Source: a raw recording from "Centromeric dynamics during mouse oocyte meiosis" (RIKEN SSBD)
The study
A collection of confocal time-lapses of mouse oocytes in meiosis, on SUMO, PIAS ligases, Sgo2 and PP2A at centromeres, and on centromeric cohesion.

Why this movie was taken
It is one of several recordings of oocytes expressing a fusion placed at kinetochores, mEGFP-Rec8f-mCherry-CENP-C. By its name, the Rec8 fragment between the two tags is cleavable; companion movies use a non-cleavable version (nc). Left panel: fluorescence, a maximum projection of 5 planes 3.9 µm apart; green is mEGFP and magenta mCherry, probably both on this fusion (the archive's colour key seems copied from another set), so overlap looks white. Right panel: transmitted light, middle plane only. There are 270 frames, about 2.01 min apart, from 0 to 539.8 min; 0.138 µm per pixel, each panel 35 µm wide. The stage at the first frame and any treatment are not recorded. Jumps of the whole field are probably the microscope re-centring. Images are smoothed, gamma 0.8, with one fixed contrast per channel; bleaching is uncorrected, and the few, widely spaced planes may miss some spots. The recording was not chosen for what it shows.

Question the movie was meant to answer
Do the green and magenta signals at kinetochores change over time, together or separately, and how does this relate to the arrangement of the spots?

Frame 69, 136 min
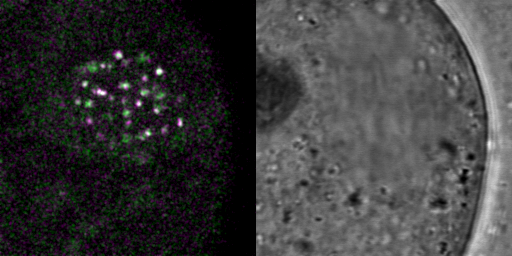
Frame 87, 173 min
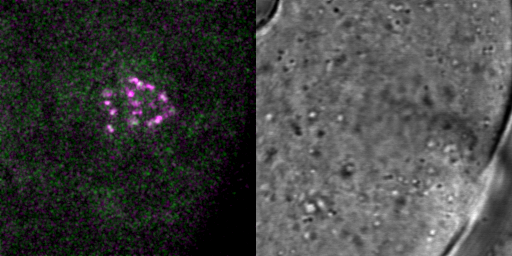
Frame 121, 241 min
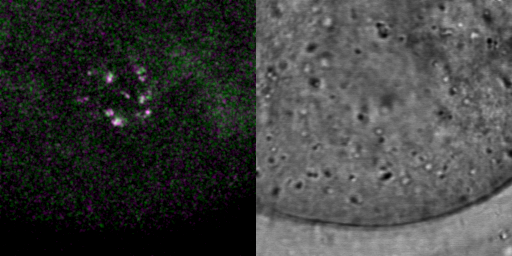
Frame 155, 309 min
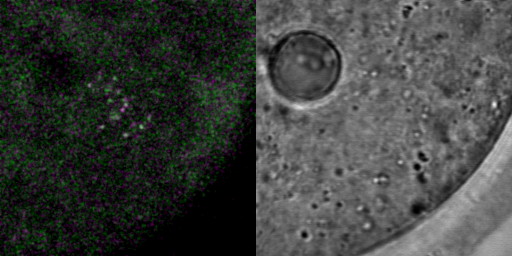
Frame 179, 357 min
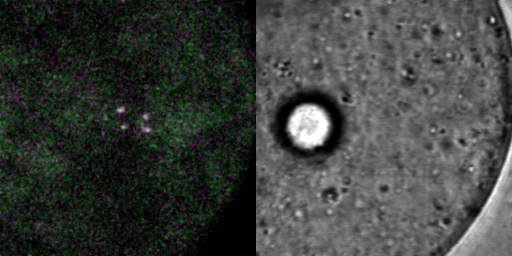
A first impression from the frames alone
Kinetochores regain mEGFP within about an hour of cleavage while mCherry barely changes. Frames: kinetochores are strongly mCherry-dominated at 173 to 185 min and mixed again by 215 to 231 min. Notes give about a half rise in mEGFP with about a tenth fall in mCherry. A cut molecule cannot regain its tag, so uncut fusion must arrive. Inference: CENP-C may exchange quickly at this stage, or new fusion may load with mature mEGFP and still dark mCherry. This would show unusual turnover of an inner kinetochore protein in the brief interval between divisions.

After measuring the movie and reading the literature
Cut kinetochore reporter is replaced between divisions
In three of three mouse eggs that divided with a cuttable fluorescent reporter on their chromosome attachment sites, the cut copies faded over about an hour and uncut copies took their place, but whether the carrying protein itself normally swaps then was not tested.

What is missing comes first: there is no photobleaching, no translation block and no cleavage-independent CENP-C label, so exchange is not demonstrated. What is seen is a colour change that reverses.

At anaphase I, separase is expected to cut the Rec8 linker, freeing mEGFP and leaving mCherry-CENP-C. In the main oocyte the mEGFP/mCherry ratio falls from 1.05 to about 0.47 within 16 min, then climbs to 0.90 by frames 114-120. Raw gamma values, mCherry-only detection and a pixel slope agree in direction, though mCherry-only detection gives a less complete return (0.76 against 0.95 before).

The first reader's account of the channels needs correcting. In the quoted frames mEGFP is nearly level and mCherry falls by a third; much of the mEGFP gain is earlier. Over the whole recovery mEGFP gains 30-40%, not far above the roughly 20% scatter of a non-cleavable control, so the main movie alone proves little about absolute gain.

The pattern repeats. All 3 dividing cleavable oocytes show the drop and rise; 2 of 3 regain the full ratio, while L9 reaches 0.77-0.82 before the view moves. mEGFP about doubles in L9 and L10 by fixed windows. The mCherry excess declines with half-times of 25, 28 and 25 min, with small late reversals. One cleavable oocyte that does not divide shows no change. In 2 of 2 non-cleavable oocytes that pass anaphase I the ratio shows no dip; one drifts slowly upward. The sparse maximum projection and clipped contrast can distort totals, but would affect these controls as well.

A cut molecule cannot regain its green tag, so intact fusion very probably binds in this interval (inference, about 85%). Why cut molecules leave is untested: ordinary CENP-C exchange, or selective destruction of a fragment with a new N-terminus, a lead from memory that I could not document. Stored and newly made fusion cannot be told apart.

Exchange would fit known behaviour. The nearest paper I opened finds CENP-C mobile in interphase and less so in mitosis in chicken cells, tied to CDK1; fly oocytes exchange it in prophase I. What is left as new is the setting: mouse oocytes, between the divisions, within about an hour, in three oocytes. The likely source paper could not be opened and may already show the recovery. For anyone using such a sensor, a return of green reflects reloading of intact reporter and is not a simple readout of separase.

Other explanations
1. Selective instability of the cut fragment (N-end rule, from memory; no open paper found in one search). FOR: regular loss of cut molecules. AGAINST as sole cause: mEGFP also rises about twofold in 2 of 3 oocytes. Untested; about 40% as the main reason cut molecules leave.
2. Net loading on top of stable cut molecules. FOR: in L9 both colours rise by similar amounts at first (frames 43-53). AGAINST: the mCherry excess then falls to near zero; no sustained gain in nc oocyte 160224_mut_L5. About 15% as main cause.
3. New fusion with dark mCherry. FOR: nc 160212_mut_L5 drifts 0.96 to 1.19 over 6.4 h, and L10 ends above its start (1.19 to 1.26). AGAINST: no post-anaphase jump in 2 of 2 nc oocytes. About 5%.
4. Projection, focus, bleaching, display scaling. The files are maximum projections of 5 planes 3.9 µm apart, smoothed, with clipped display contrast. This can change absolute totals (nc scatter about 20-25%) and saturates red in the trough. It would act on nc movies too, whose ratio stays flat in 2 of 2. About 3% for the ratio; larger for the size of the main movie's mEGFP rise.
5. Rebinding of the freed mEGFP-Rec8 fragment. AGAINST: it would not be expected to restore the old ratio nor remove cut mCherry. Not tested; about 4%.

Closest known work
NEAREST: PMC8942963 (passages opened). FRAP in chicken DT40 cells: CENP-C highly mobile in interphase, less so in mitosis (Imax 0.748 against 0.620), with CDK1-dependent CENP-A binding; it cites similar human data. Same: cell-cycle-gated CENP-C mobility. Left as new: replacement of a CENP-C fusion within about an hour between meiosis I and II in mouse oocytes, in 3 oocytes, by a cleavage tag rather than FRAP.
PMC10721191 (passages opened): fly oocyte CENP-C exchanges during prophase I. Different: stage, species, days.
PMC12436617 (passages opened): mouse oocyte separase sensor on chromosomes; no kinetochore recovery in the passages read.
PMC8629431 (passages opened): eGFP-CENPC as a kinetochore marker in mouse oocytes; no turnover in the passages read.
PMC4191886 (passage opened): centrosomal separase sensors, stable by FRAP.
PMC13679647 (passages opened): exogenous CENP-C loads onto mouse oocyte kinetochores; no turnover between divisions in the passages read.
PMC8013787 (passages opened): no such reporter in the passages shown.
PMC12017502 (abstract only): separase biosensor in mouse meiosis I.

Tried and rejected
A fixed-circle total was unusable when spots were spread. L9 polar-body kinetochores: red-detected ratio 0.45 after anaphase, 0.73 at frames 86-92, 0.83-0.85 from frame 117; weak, blurred and off-screen in between, so not relied on. L9 after about frame 76 was not used for the oocyte set, because the view moves to the polar body, so the script's full-recovery frame for L9 (79) is discarded. A late joint fall of both colours in the main movie (to about 19k at frames 135-160) was dropped as evidence of unloading: L10 does not share it (mCherry 44.9k to 50.2k, mEGFP 45.3k to 63.7k). The mCherry rise just after anaphase was not read as loading, since compaction and depth change then. The nc movies were not run through the peak-fold script; their fixed windows serve as control.

